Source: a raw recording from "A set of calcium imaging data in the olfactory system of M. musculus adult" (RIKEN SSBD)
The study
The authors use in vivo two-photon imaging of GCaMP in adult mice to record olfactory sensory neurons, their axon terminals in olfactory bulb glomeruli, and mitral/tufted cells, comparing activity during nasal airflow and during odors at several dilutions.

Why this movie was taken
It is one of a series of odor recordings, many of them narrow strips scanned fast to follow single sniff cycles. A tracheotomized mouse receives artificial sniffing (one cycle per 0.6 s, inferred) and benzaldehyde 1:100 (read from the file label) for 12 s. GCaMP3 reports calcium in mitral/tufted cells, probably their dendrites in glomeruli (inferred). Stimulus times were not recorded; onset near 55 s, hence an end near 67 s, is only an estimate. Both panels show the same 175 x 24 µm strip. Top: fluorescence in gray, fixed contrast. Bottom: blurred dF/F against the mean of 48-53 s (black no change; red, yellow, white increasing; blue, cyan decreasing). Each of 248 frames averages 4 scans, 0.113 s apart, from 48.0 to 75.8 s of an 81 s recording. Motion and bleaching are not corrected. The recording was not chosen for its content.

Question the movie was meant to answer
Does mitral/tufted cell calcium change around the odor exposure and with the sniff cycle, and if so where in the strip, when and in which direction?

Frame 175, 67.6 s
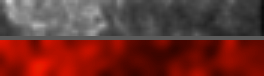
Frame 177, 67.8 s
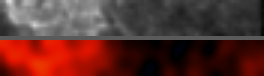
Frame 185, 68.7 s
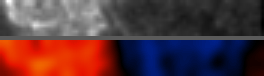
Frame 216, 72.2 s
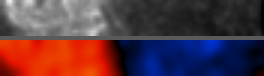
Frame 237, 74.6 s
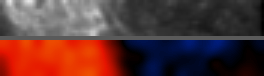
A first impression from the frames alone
The patch that odor did not excite enters a sustained calcium plateau after odor ends. Frames: the patch sits near or 5-10% below baseline during odor, jumps to about 23% above it at 67.6 s as its neighbour decays, and ripples between about 31% and 57% until the movie ends, without decay. The same strands as before odor brighten, and the notes report the rise in three repeat trials. Established: mitral/tufted off-responses and rebound are known, and release from inhibition alone should restore baseline rather than overshoot it for 8 s. Inference: a lasting network change, late or residual odor drive, or rebound excitation sustained by airflow. The lack of decay is the least expected part.

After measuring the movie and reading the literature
Odor-quiet smell glomerulus brightens after the odor ends
In four of four trials from one spot in one mouse's olfactory bulb, a patch that benzaldehyde did not excite became about 30-47% brighter than before once the odor went, while its odor-excited neighbour dropped below its starting level and lost its beat-by-beat response to each artificial sniff.

What is untested comes first: no blank-valve trial, flow trace, calcium-independent channel or sensory-axon recording exists here, so the cause is inferred. Everything counted is four trials of one glomerulus pair in one animal.

Benzaldehyde excites the right patch of mitral/tufted dendrites strongly and leaves the left one flat or slightly suppressed. When the right patch falls, the left climbs to 28-47% above its 48-53 s level in 4 of 4 trials, in 197-198 of 198 small blocks. The observation is therefore real.

Several measurements narrow it. In 2 of 4 trials the plateau falls by 2-3% of baseline per second. In trial 24 the patch is 26% above baseline before offset. Trial 21 has the weakest suppression and the largest rise in the colour panel, so the rise does not simply follow the depth of suppression. The image pattern changes more than repeated baseline averages do (0.94 against 0.99), so a small focus shift is not excluded.

The sniff rhythm adds information. The left patch's ripple shrinks in odor, then returns within 3-19 degrees of its earlier phase at 1.6-2.1 times the amplitude. Because the mean rises 1.5-1.7 times, this is mostly proportional growth, and more airflow gain is not shown. The right patch is clearer: it loses 86-91% of its ripple in 4 of 4 trials while dimming by only 10-25%, which dimming alone cannot explain.

The best account is a post-odor rebound, or OFF, response in an airflow-driven glomerulus, mirrored by suppression of the odor-excited one (about 60%). Odor drive unmasked during washout is the main rival (about 22%), then a flow change (about 10%) and focus (about 5%). Release from this single neighbour fits poorly, as slow signals correlate positively in two trials and negatively in two. A network change lasting between trials is unlikely.

Averaging and blur could not make an 8 s change of opposite sign in neighbours, but the excerpt hides the first 48 s and the plateau's end.

The likely source, Iwata et al. 2017, was unreadable and the record has no text. The nearest opened paper, PMC13066794, already reports that mouse mitral/tufted glomeruli invert their activity after odor for many seconds, and PMC3578271 reports rebound after inhibition in juxtaglomerular cells. What may remain new is the fate of sniff-locked signals under fixed sniffing, chiefly their near loss in the odor-excited glomerulus. That is a modest addition to known OFF responses; blank trials, a flow trace and sensory-axon imaging would decide it.

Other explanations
1. Odor drive unmasked as benzaldehyde washes out or sensory neurons adapt, or a slow odor product. About 22%. For: early rise in trial 24; non-monotonic dose responses are common in mitral/tufted glomeruli (PMC11908152). Against: ripple sits at the airflow phase, 100-148 deg from its in-odor phase; no transient rise of the left patch at odor onset, when concentration also passes through low values (-3% to +1%). Not excluded, because odor phase may vary with dose. The search on odorant enzymes gave no direct test.

2. Change of airflow or line contamination at valve switching. About 10%. For: no flow trace or blank. Against: the two patches change oppositely, and trial 24 starts early.

3. Focus or motion. About 5%. For: the pattern falls below its split-half ceiling (left 0.94 against 0.99; boundary strand 0.66-0.81 against 0.95-0.985), and near-proportional ripple growth is what brightening by focus would give; shifts of 0.75-1.35 px exist. Against: same sign and timing in 4 of 4, and the right ripple vanishes far beyond its small dimming, which focus would not do.

4. Light spill from the neighbour: not after odor, since the neighbour is then dark. It may contribute to the in-odor left ripple, which lies 12-54 deg from the neighbour's.

5. Network change lasting across trials: about 3%. Pre-odor left level is 0.294, 0.331, 0.328, 0.295, with no build-up; intervals are unknown.

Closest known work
Nearest: PMC13066794 (opened). Awake mice, mitral/tufted dendrites in glomeruli: ON and OFF responses anticorrelated (median 123.8 deg), ON-responders suppressed after odor, others activated, rebound after suppression mentioned, odor information lasting 10-15 s after one odor and through the 55 s interval with repeats. Same: compartment, reciprocity, duration. Different: awake free breathing, 1-5 s odors; no split by sniff phase in the passages read. Left as possibly new: what happens to sniff-locked modulation, above all its near loss in the ON glomerulus.

PMC3578271 (opened): juxtaglomerular OFF cells; rebound above prestimulus rate in 4 of 7 odor-inhibited cells. Different cells, 2 s odors.

PMC8059884 (opened): mitral/tufted suppression nearly always comes with glutamate suppression; no OFF plateau in passages read.

PMC3027679 (opened): odorless artificial airflow drives some rat mitral/tufted cells; no post-odor result in passages read.

PMC7378796 (opened): sniff-locking without odor is known. PMC5719977 (opened): adaptation to background odor; no OFF plateau in passages read. PMC11908152 (opened): non-monotonic dose responses.

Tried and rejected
Raised airflow gain as a firm claim: withdrawn, since amplitude grew 1.6-2.1 times and the mean 1.5-1.7 times. Pattern preservation as proof against focus: weakened by the split-half ceiling. General absence of decay: 2 of 4 fall. Single-neighbour disinhibition: signs differ between trials. Carry-over between trials: no baseline build-up. Saturation (0.03-0.04%) and repeated frames: none of note. Ripple as noise: most off-frequency fits lie well below the pre-odor ripple, but the remaining right-patch ripple after odor is at or a little above its null.

Processing: averaging four scans, blur and gamma cannot create a change lasting 8 s with opposite signs in adjacent patches, but the unknown gray black level affects its size and modulation depth. The excerpt starts at 48 s and stops at 75.8 s of 81 s; the patch may have been brighter before 48 s, so 'above baseline' means above 48-53 s only, and the end of the plateau is cut off.

